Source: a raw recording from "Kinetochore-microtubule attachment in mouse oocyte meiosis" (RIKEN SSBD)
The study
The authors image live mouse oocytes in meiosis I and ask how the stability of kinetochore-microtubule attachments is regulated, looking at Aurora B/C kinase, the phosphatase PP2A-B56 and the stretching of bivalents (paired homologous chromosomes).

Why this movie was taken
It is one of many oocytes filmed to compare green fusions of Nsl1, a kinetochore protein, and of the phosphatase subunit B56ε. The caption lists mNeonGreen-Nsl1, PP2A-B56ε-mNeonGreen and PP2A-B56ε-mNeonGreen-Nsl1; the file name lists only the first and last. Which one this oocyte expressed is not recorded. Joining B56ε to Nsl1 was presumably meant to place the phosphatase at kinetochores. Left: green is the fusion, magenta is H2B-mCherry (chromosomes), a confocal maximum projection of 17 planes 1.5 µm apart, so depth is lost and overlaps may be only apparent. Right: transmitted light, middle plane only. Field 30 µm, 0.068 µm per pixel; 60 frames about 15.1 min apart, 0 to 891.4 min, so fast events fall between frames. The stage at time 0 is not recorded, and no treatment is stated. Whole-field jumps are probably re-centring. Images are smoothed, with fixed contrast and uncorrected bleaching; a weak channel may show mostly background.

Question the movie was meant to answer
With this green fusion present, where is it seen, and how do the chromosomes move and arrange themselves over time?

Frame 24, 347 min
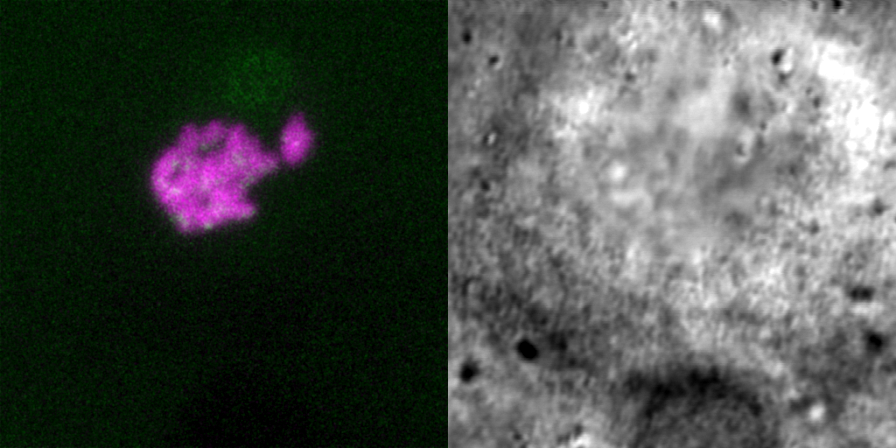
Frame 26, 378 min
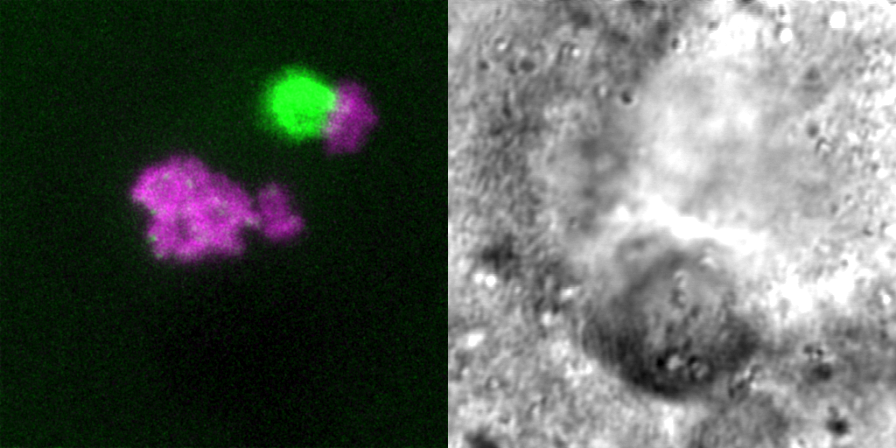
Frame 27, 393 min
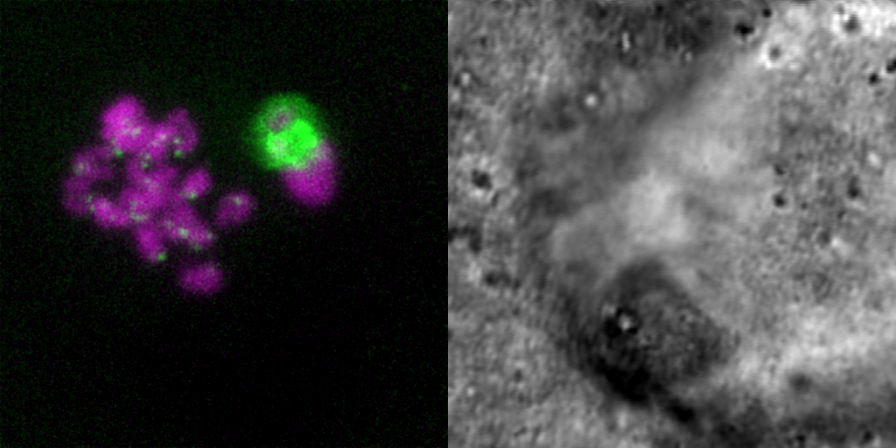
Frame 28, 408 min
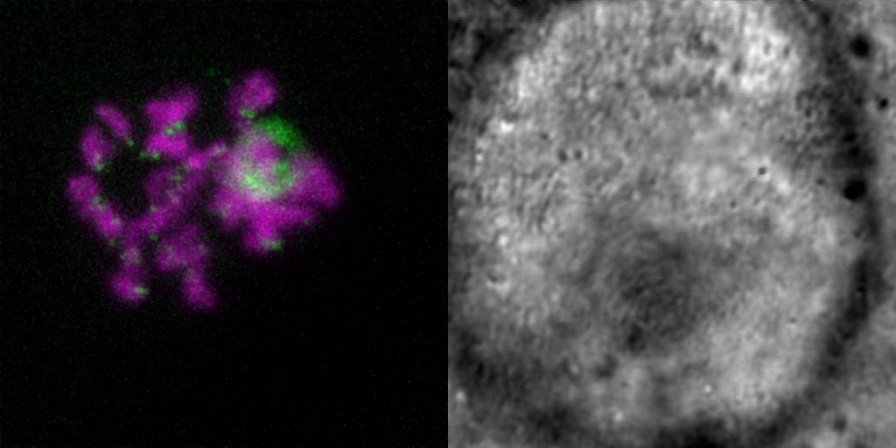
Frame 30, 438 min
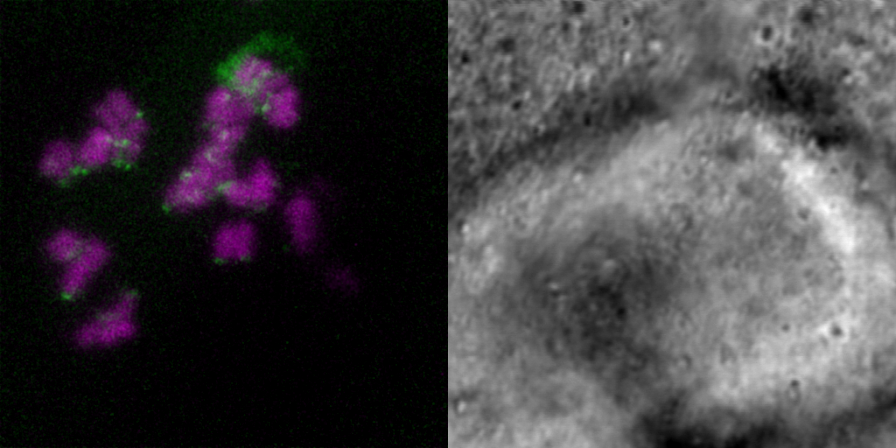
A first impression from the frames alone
The fusion builds a bright, chromatin-free disc that becomes a ring and then a cap at the polar-body neck. Seen: after anaphase I an H2B-free disc about 5-6 µm across appears. It is faint at 347 min and far brighter than any kinetochore at 378 min. It shows a hollow at 393 min, is patchy and ring-like at 408 min, forms a cap at 438 min and a streak at 453 min. Known: mouse oocyte midbodies form rings and caps (PMC10602078), and PP2A-B56 has been placed at the anaphase central spindle in other cells. Inference: this is a midbody. Nsl1 alone would not be expected there, so the disc could identify a B56ε-containing construct, or show kinetochore-tethered phosphatase being relocated. My summary records that one of three other oocytes formed such a disc, also with early anaphase, so the structure may track the construct. Part of the jump at 378 min may be depth.

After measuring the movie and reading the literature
Green fusion protein probably marks the polar-body midbody
In two of four filmed mouse oocytes, the two that divided earliest, the green fusion gathers between the separating chromosomes and then forms one bright body, about 6 micrometres across in this movie, that is probably the midbody where the polar body pinches off.

The deciding tests could not be run: there is no midbody or tubulin marker, no raw depth stack and no record of which fusion each oocyte carried. What follows separates what was seen from what is inferred.

When an oocyte finishes meiosis I, microtubules between the separating chromosomes bundle into a central spindle and are squeezed into a midbody at the polar-body neck. In 2 of 4 oocytes the green fusion follows that path. In this one, diffuse clumps lie between the chromosome sets at 317 min, and by 332 min there is one body about 5.8 µm across, poor in H2B. In L27 clumps appear at about 287 min, then a compact body beside the polar-body chromosomes.

Two parts of the first account need narrowing. The body did not build up between 347 and 378 min: it was already bright at 332 min. Its dip coincides by eye with loss of the polar-body chromosomes from view, which points to depth; my H2B measure supports this at 362 min but is uninformative at 347 min. It clearly outshines the median kinetochore in only 3 of 9 frames. The later ring, cap and streak could come from tilt and overlap in the projection, and L27 could not test them because its body is cut by the field edge.

L5 and L2 show no such body. L5 lacks its anaphase frame and L2 is dim, so these are imperfect negatives, and both have small unexplained spots. The disc-forming pair entered anaphase at about 287 and 317 min and had small nuclear spots; the others at about 453-483 and 480 min, with larger patches. Four oocytes cannot prove two conditions.

I think the body is a midbody (about 90%), because place and approximate timing fit the published mouse structure. Recruitment through B56ε is likely (about 70%): B56 is known on the anaphase central spindle in worm oocytes and reported in human cells (cited). Nsl1 alone remains possible. Movement from kinetochores is not supported, since kinetochore signal falls in L5 too.

The nearest paper opened is PMC7787666. What may be new is an Nsl1-linked B56ε at a mouse meiotic midbody, if the construct is confirmed. The source paper could not be opened, so it may already mention this. Within limited searches I found no such report in print. It is a new case of a known kind, and a caution that a phosphatase aimed at kinetochores may also sit elsewhere after anaphase.

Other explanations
1. Nsl1 itself, or surplus kinetochore protein, goes to the midbody (about 25%). For: Nsl1 is in both constructs in the file name, and no known Nsl1-alone control exists. Against: no such body in L5, whose kinetochores are as bright (median 175-199 before anaphase). Searches found no mammalian midbody Nsl1, weak evidence.
2. Aggregate, debris or autofluorescence (about 6%). For: unexplained small spots in L5 and L2. Against: midzone precursor, timing, and repetition in L27.
3. Free fluorophore or thick cytoplasm (about 2%). Against: sharply bounded and much brighter than the surrounding cytoplasm.
4. Bleed-through or display (about 1%). Against: H2B is low inside at frames 23-26.
5. For the frame 24-25 dip, a true change in amount rather than depth (about 15%); frame 24 H2B measure is uninformative.

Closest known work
Nearest, opened: PMC7787666. GFP-tagged B56 subunits lie on the anaphase I central spindle of C. elegans oocytes, dependent on a BUB-1 LxxIxE motif. Same: B56 on the oocyte central spindle. Differs: worm, endogenous tags, no Nsl1 tether, no midbody ring or cap in passages read. Left as new, if the construct is confirmed: the mouse, the Nsl1-linked B56ε, and the compact midbody stage.
PMC10654508, opened, published version of PMC10602078 (search hit only): mouse meiotic midbody with MKLP1 ring and cap. Same: place and approximate timing. Differs: no PP2A or Nsl1 fusion in passages read.
PMC7108865 and PMC12357305, opened: cite earlier work for KIF4A-PP2A-B56 at the anaphase central spindle in mitosis; the original (Bastos 2014) was not found.
PMC7253481, opened: Prc1 at mouse oocyte kinetochores, then the anaphase I midzone. Differs: another protein.
PMC7072534, opened: review; no matches for midzone, central spindle or midbody.

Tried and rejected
Gradual assembly from 347 to 378 min: rejected, frame 23 is already bright. Relocation from kinetochores: not supported. Kinetochore medians fall at anaphase in main (154, 118, 97, 80) and L27 (154, 89, 75), but also in L5, which shows no disc (175 to 94), and depth confounds them. Disc to ring to cap as assembly steps: not separable from tilt and overlap, and not seen in L27. Small spots in L5 and L2 as tiny midbodies: undecided. Assigning constructs by brightness across movies: not valid, because contrast is set per movie.
Projection check: a maximum projection with 15 min sampling could create the overlap with chromosomes, the brightness dip, and the apparent ring and cap shapes. It would not by itself create a bright, chromatin-poor body in two oocytes. Fixed contrast and saturation hide structure at frame 26.

